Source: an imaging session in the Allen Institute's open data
# Cells that fire when their part of the screen is empty

In this mouse, most of the active excitatory neurons imaged in the upper layers of primary visual cortex fired more to a blank grey screen than to moving stripes. Full-screen gratings suppressed three cells for every one they drove, and cut the summed activity of the population to a third. The difference was largest when the mouse moved and shrank greatly in long spells of stillness.

The silence had a structure. In many of the shallower cells, a small patch of stripes removed most firing, provided it fell on the part of the visual field that the neighbouring cells watched. Where those neighbours had a receptive field, these cells had a hole. When a grating ended, the returning activity still faintly reflected what it had been.

## The circuit and the experiment

Primary visual cortex (V1) holds a map of the visual field. Signals from the thalamus arrive mainly in layer 4 and pass up to the pyramidal cells of layer 2/3, which send them on to other cortical areas. These cells also receive input related to movement and arousal, and they are held in check by local inhibitory neurons. A pyramidal cell's firing reflects the balance of all three, so a stimulus can lower it as well as raise it.

Here the calcium indicator GCaMP6f was expressed in upper-layer excitatory cells of the Cux2 line, in a 16-week-old male. Four sites in V1, each 400 µm across, were imaged about 9.5 times a second. Each site had an upper plane at 130–140 µm and a lower plane at 250–260 µm. Of 328 detected objects, 156 were cell-sized and showed clear calcium transients: 62 upper and 94 lower, a small share of the neurons present. "Activity" below means firing as estimated from the calcium signal.

The mouse had no task and was free to run on a disc. For ten minutes it saw small patches of grating, back to back for a quarter of a second each, at 81 positions 10° apart. For the next 56 minutes it saw 1,500 gratings at 80% contrast, each lasting 1 s and followed by a 1.25 s gap. I take these to be full-screen and the gaps grey, though the records state neither. There were 100 kinds, combining four orientations, five stripe spacings (0.02–0.32 cycles per degree) and five drift rates (1–15 Hz). All measurements below come from this one session.

## Gratings turn most cells down

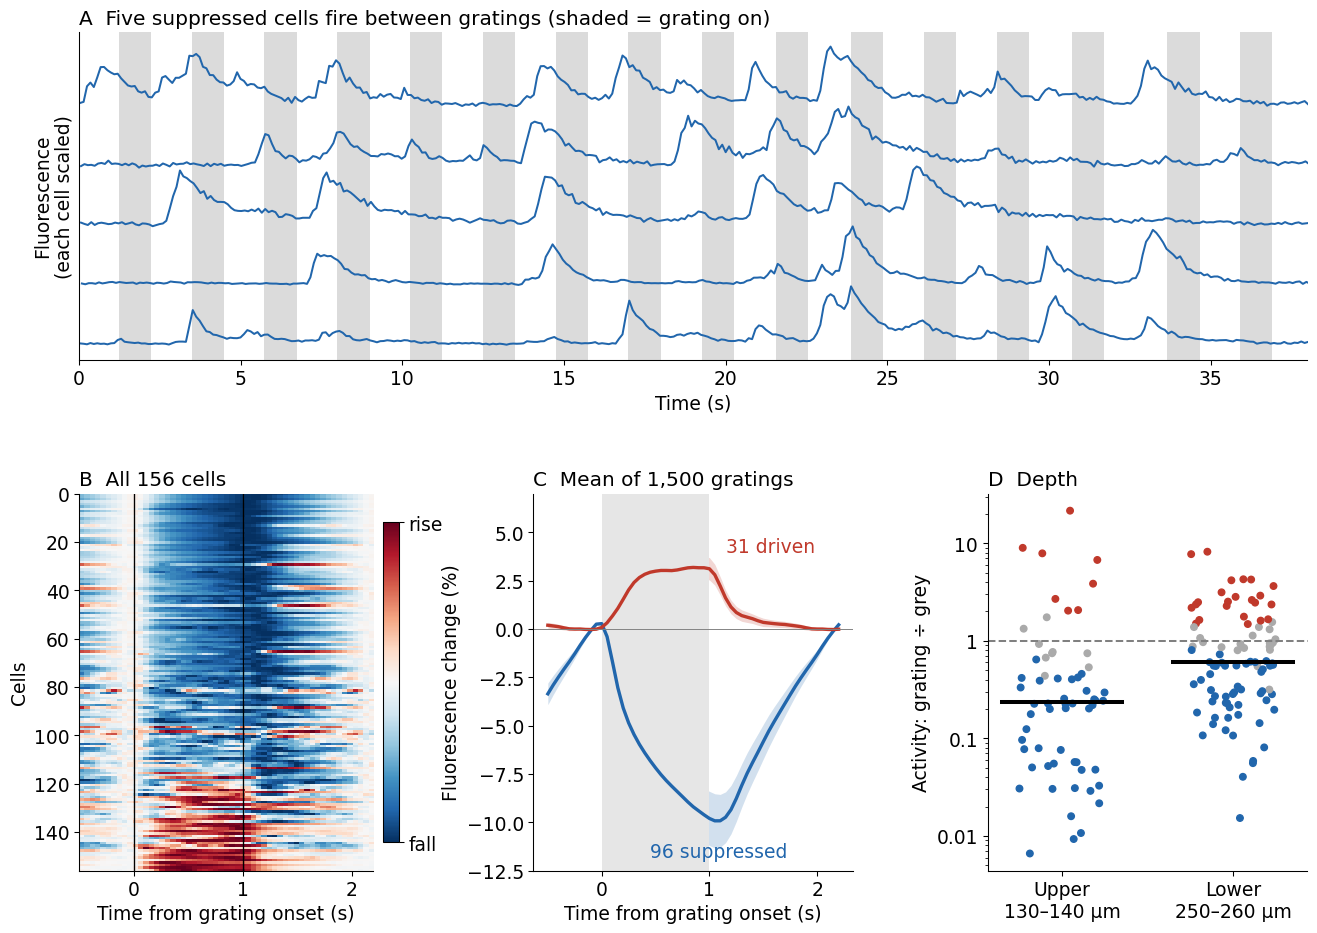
Averaged over all gratings, 96 cells (62%) were reliably less active during the grating than in the grey gap. I call these suppressed. Another 31 (20%) were driven, and 29 showed no net change. The median suppressed cell kept 23% of its grey-screen activity. Its transients typically began in the gap and decayed through the next grating, so that its average trace is a sawtooth (panels A–C). Panel A shows unusually busy firing: the median suppressed cell gave a large transient in only about one gap in 25.

Excitation was selective, and suppression was broad. In all, 58 cells were excited by at least one of the 100 gratings, but only five of those were suppressed cells. Every orientation, spacing and drift rate held the median suppressed cell to between 16% and 29% of its grey level, although in over half the remaining activity varied with spacing and rate. None of the 100 gratings brought the population's summed activity up to what grey produced. That sum leans on a few cells: the 16 most active supplied half of all grey-screen activity, and all 16 were suppressed. Even so, the median cell of the whole population fell to 45%.

This was a real loss of firing. The suppressed cells' large, sharp transients, which a passive dimming of the tissue would barely affect, began about eight times less often during gratings. The surrounding mesh of axons and dendrites dimmed too, but the cell bodies lost about four times as much light, and subtracting that background in full still left 82 cells suppressed. Movement was not the cause either, since 95 of the 96 remained below their grey level when the mouse was still.

Other work suggests why such strong stimuli might do this. Layer 2/3 contains more pyramidal cells that prefer low contrast than deeper layers do. High-contrast gratings recruit somatostatin interneurons, which inhibit pyramidal cells, and suppress the VIP interneurons that normally restrain the somatostatin cells (Millman et al., 2020, eLife). Inhibition pooled from many differently tuned neighbours would act for every kind of grating, as the suppression here did.

## A hole where the receptive field should be

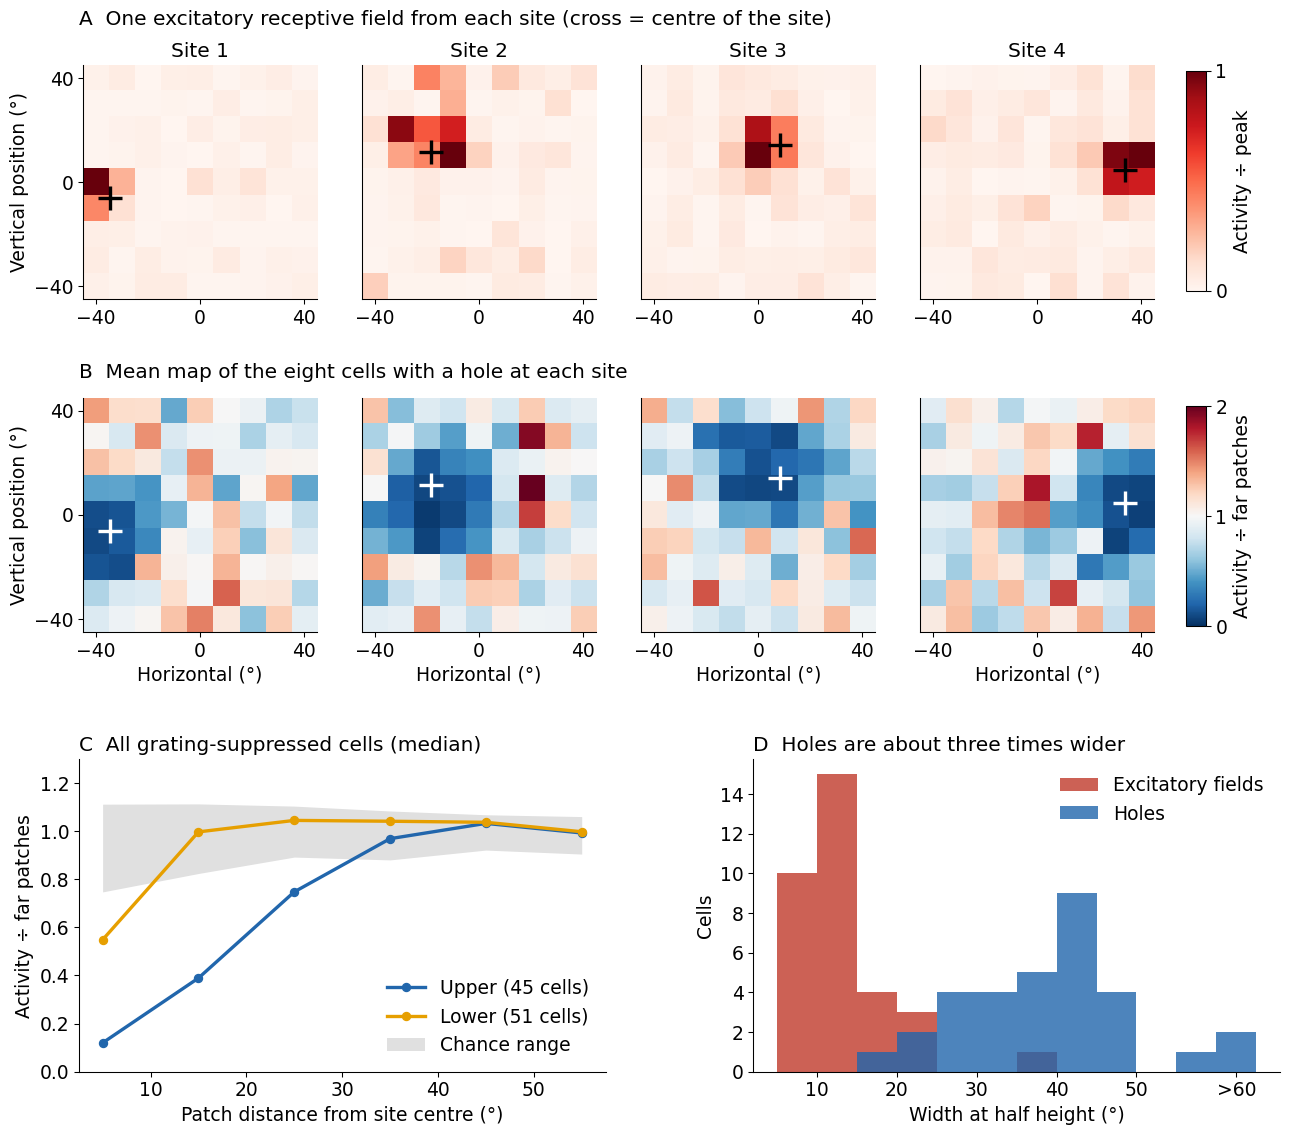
The small patches revealed 33 cells with strong, compact excitatory receptive fields (panel A). These placed the four sites along a sweep of the visual field, centred at about −35°, −19°, +8° and +34° horizontally.

Another kind of map was just as common. In 32 cells, patches within 20° of the site's centre reduced activity to about a fifth of the level seen with patches more than 40° away (panel B). Of these 32 cells, 29 were also suppressed by full-screen gratings. Holes found in the first five minutes recurred in the second five in 21 of 23 cells. They were about equally deep for all three patch orientations, and were present both in running (17% of the far level) and at rest (38%).

The holes followed the cortical map. At each site, the average dip of the suppressed cells lay within about 10° of the centre given by their neighbours' excitatory fields. One and the same patch therefore silenced cells at one site and left those at a distant site firing. A global cause, such as a startle, a blink or stray screen light, could not do that.

Holes were about 40° wide at half depth, against about 12° for the excitatory fields (panel D). Both figures depend on the patch's unrecorded size, and the smaller is near the limit of the 10° grid. Firing thresholds also tend to narrow a peak and broaden a trough, so the underlying inputs may differ less. Some cells were excited at spots on the rim of the hole, but the group had no excitatory ring: patches 25–45° from the centre left activity at 99% of the level for the most distant ones.

A small stimulus thus excites some cells and, over a wider territory, quiets others. Lateral inhibition is a plausible mechanism. Somatostatin cells, which gather excitation from a wide area of cortex, are one candidate, though they respond best to large stimuli (Adesnik et al., 2012, Nature). Calcium imaging cannot tell added inhibition from withdrawn excitation, and some of the suppression could be inherited from earlier in the visual pathway.

## Suppression is stronger nearer the surface

Little more than 100 µm of depth changed the balance. During gratings the median upper cell kept 24% of its grey activity and the median lower cell 60% (first figure, panel D). The difference had the same sign at all four sites and remained after allowing for the cells' brightness and noise. At least one grating excited 21% of upper cells and 48% of lower cells.

Holes were also mostly superficial, occurring in 24 of 62 upper cells and 8 of 94 lower cells. Upper cells did not merely have more activity to lose. Among the more active half of the suppressed cells, 17 of 24 upper cells had a hole, against 5 of 24 lower cells. The typical lower suppressed cell dipped only for patches within 10° of the centre, whereas the typical upper one was affected out to 20–30° (second figure, panel C).

The upper cells were not blind to stripes: 17 of the 33 compact excitatory fields belonged to them. What cells with such fields seemed to reject, at either depth, was a large stimulus. All 33 responded less to a full-screen grating than to their best patch of the same spacing and drift rate, with a median of just 2% of the patch response. The two stimuli came at different times in the session and the mouse ran more during the patches, but at rest the figure was still under 10%.

Responsiveness to gratings is known to nearly double from the top of layer 2 down to layer 4, and stronger surround suppression near the surface was one explanation offered (O'Herron et al., 2020, eNeuro). This session fits that idea. It adds that many superficial cells which would be scored as unresponsive are responding strongly, in the downward direction.

## Cells stop quickly and restart at their own pace

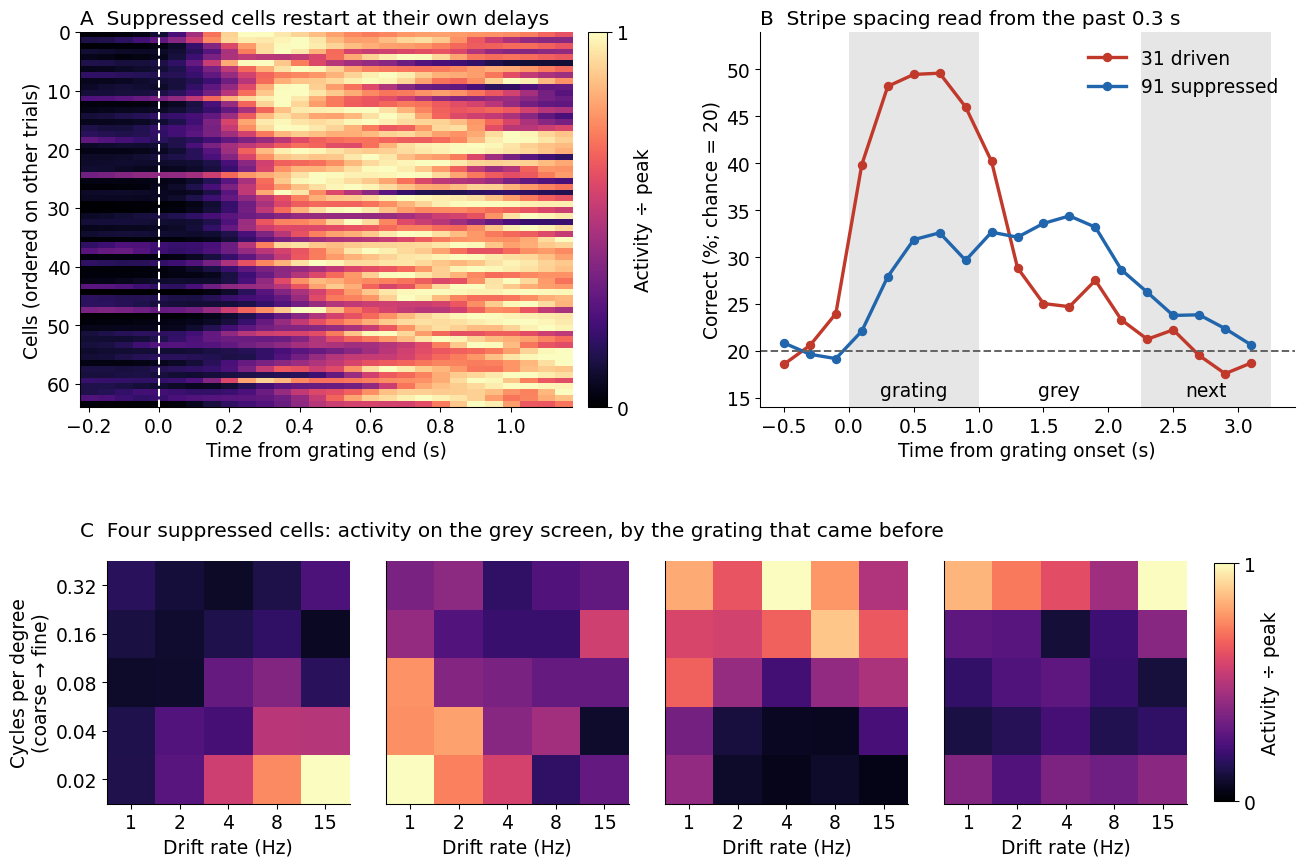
The suppressed cells' fluorescence fell fastest about 0.1 s after a grating appeared, roughly one imaging frame. The driven cells rose fastest at about 0.2 s, but that estimate is too loose to say which group changed first. When the grating ended, the order was clear. Driven cells fell fastest after about 0.1 s, and suppressed cells rose fastest only after 0.3 s. For a brief moment both groups were quiet.

The restart was staggered (panel A). Among the 64 most clearly suppressed cells, the median cell was halfway back after 0.3 s, and the middle 80% ranged from 0.2 to 0.6 s. Cells largely kept their places in this order, with a rank correlation of 0.76 between alternate trials and 0.67 between the two halves of the grating period. About one suppressed cell in six fired reliably more early in the gap than late, as a classic "off" response would. Nearly twice as many fired more late.

The cells also did not need a recent grating in order to fire. In the final minute, after the gratings had stopped, 78 of the 96 were more active than they had been during the late gratings, by a median factor of 1.8 across all 96. The mouse was exceptionally still then, and the median cell reached about 85% of its level in gaps during similar stillness. Rebound therefore probably supplies only a small part of the gap activity. A plausible account is that inhibition fades over a few tenths of a second and each cell resumes when its own background drive wins out.

## The grey screen carries a trace of the last grating

Every gap showed the same grey, yet in 64 of the 96 suppressed cells the activity in it depended on the spacing and drift rate of the grating just gone. Cells differed in what they favoured (panel C). Thirteen fired most after the coarsest, fastest grating, and 19 after one of the finest. In the 39 cells that showed such a preference in the first half of the gratings, favoured stimuli were followed by about twice as much activity as unfavoured ones in the second half. The effect was faint, typically explaining 2% of a cell's trial-to-trial variation. Only two suppressed cells individually showed a dependence on the preceding orientation.

Information about the stimulus thus outlasted it (panel B). During a grating, the driven cells identified which of five spacings was on the screen in about 50% of held-out trials, where chance is 20%. Shortly after it ended they managed 25%. The 91 suppressed cells that no grating excited scored 33% during the grating and 34% after it. Much of that late advantage lay in numbers, since random sets of 31 scored about 28%. The full group retained orientation more weakly, at about 31% against a chance level of 25%. The trace faded to near chance during the next grating.

This was not leftover calcium or a change in running. The dependence survived in 62 cells after allowing for both, and spacing could still be read on 32% of trials with the mouse at rest. Nor did the gap mirror the preceding suppression (median correlation across gratings 0.04), although calcium cannot show how far below threshold a silent cell was pushed.

My guess is adaptation. One second of stripes may tire the particular inputs tuned to that spacing and rate, briefly shifting the balance in the cells they supply. A trace that depends more on spacing and rate than on orientation could arise as early as the retina or thalamus. Nothing here shows that the mouse uses it.

## Movement raises the firing and gratings cancel it

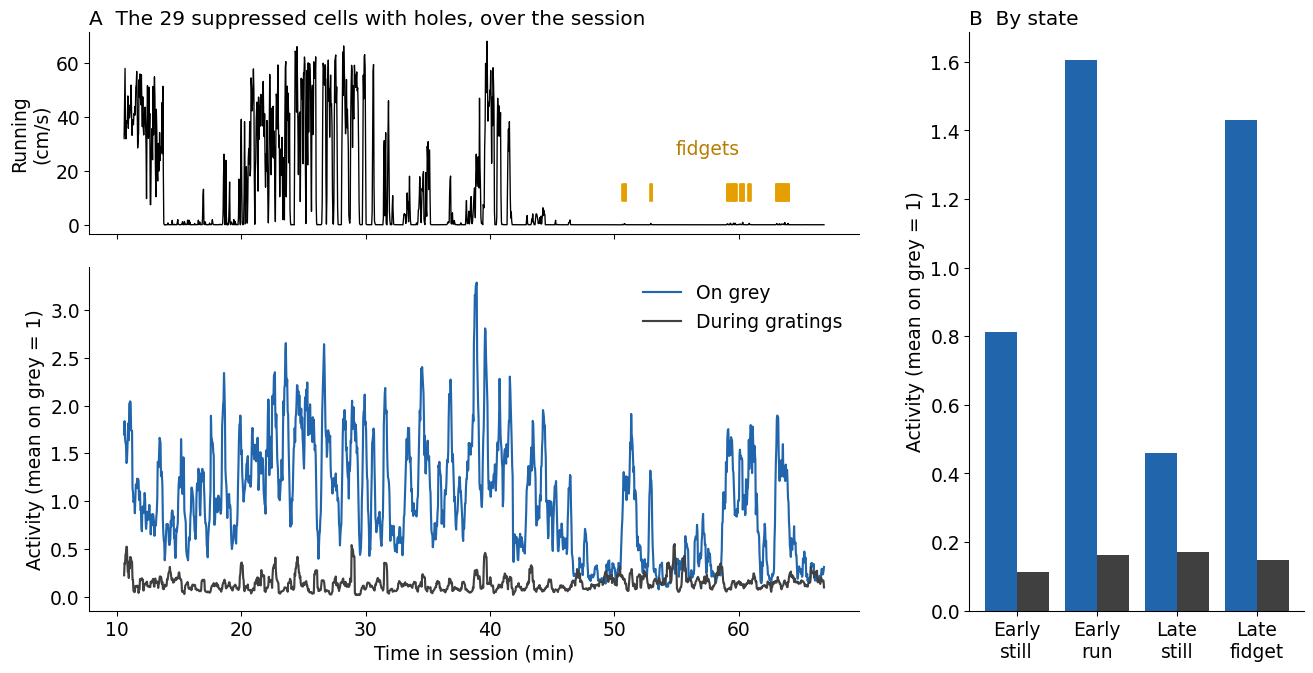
The mouse ran in bouts for about the first 42 minutes and then largely stopped. During that early period, the 29 suppressed cells with holes were on average twice as active on grey when it ran as when it stood still. On a scale where each cell's average on grey is 1, they rose from 0.81 to 1.61.

That average was similar for creeping at under 5 cm/s (1.46) and sprinting at over 40 cm/s (1.63), but only because opposite preferences cancelled. About a quarter of these cells fired roughly three times as much in a sprint as at a creep, and a similar number fell to a third or less. Their speed preferences held between earlier and later bouts (rank correlation above 0.8).

In the last 20 minutes the group's grey-screen activity at rest sank to 0.46, which might have looked like a fading recording. But in six short episodes the mouse fidgeted, moving the disc at under 1 cm/s on average, and activity returned to 1.43. Arousal may therefore matter as well as speed, though no pupil measurement was available to confirm it.

Through all these states, their activity during gratings stayed between 0.11 and 0.17. Behaviour changed the grey-screen level more than threefold and a grating removed nearly all of the difference. The driven cells did the opposite. Running raised their grating responses 1.6-fold and left their grey-screen activity unchanged. Running is known to strengthen the responses of somatostatin cells to large stimuli (Dipoppa et al., 2018, Neuron), which could let inhibition keep pace with the extra drive.

The suppressed cells were not all alike in this. Running raised grey-screen activity in 37 of the 96 but lowered it in 33, and even among the 29 with holes it raised 18 and lowered 7. These differences were lasting, with a rank correlation of 0.79 between earlier and later bouts. Being suppressed by stripes and being excited by movement are separate properties that often coincide.

## Cells keep their roles through the hour

Each cell's balance of grating and grey activity was much the same in the two halves of the grating period (correlation 0.89). No cell went from reliably suppressed to reliably driven, or the reverse. The size of the effect did change. Gratings cut the population's summed activity to 25% of its grey level during running, but only to 77% once the mouse had been motionless for over a minute, which happened mostly late in the session. A quiet animal had much less ongoing firing to suppress.

The excited cells had conventional preferences. Of the 58, 34 preferred the slowest drift. Among the 33 that were orientation-tuned in the first half, 29 kept the same best orientation in the second. Finer tuning shifted a little: responses to the 100 gratings correlated at 0.53 between early and late repeats, against 0.63 between interleaved ones. The change in the mouse's state, or the 3–14 µm drift of the focal planes, could account for this. Whether a cell is suppressed or driven may reflect its wiring, with behavioural state setting how strongly that shows.

## What such cells might be for

The session shows a group of mostly superficial cells, excitatory by their genetic label, that tend to fire when the animal is active and stop when moving contrast covers their part of the visual field. That combination resembles the "mismatch" neurons of layer 2/3, which are thought to weigh movement-related excitation against visually driven inhibition, and so to fire when a moving mouse does not see the motion it expects (Widmer et al., 2022, eLife). On that reading, the hole is the region of space in which each cell checks for visual motion.

This remains a guess. The screen was never coupled to the mouse's running, only a minority of the cells fired more the faster it ran, and running lowered the activity of a third of the suppressed cells. They could equally be cells that prefer faint or small stimuli, and that fire on grey because nothing is inhibiting them. A single contrast and an unbroken series of strong gratings cannot separate these ideas. The fractions also describe only cells active enough to be detected, which favours those that fire on grey. Within that population, the commonest effect of a large grating was to make a cell fire less.

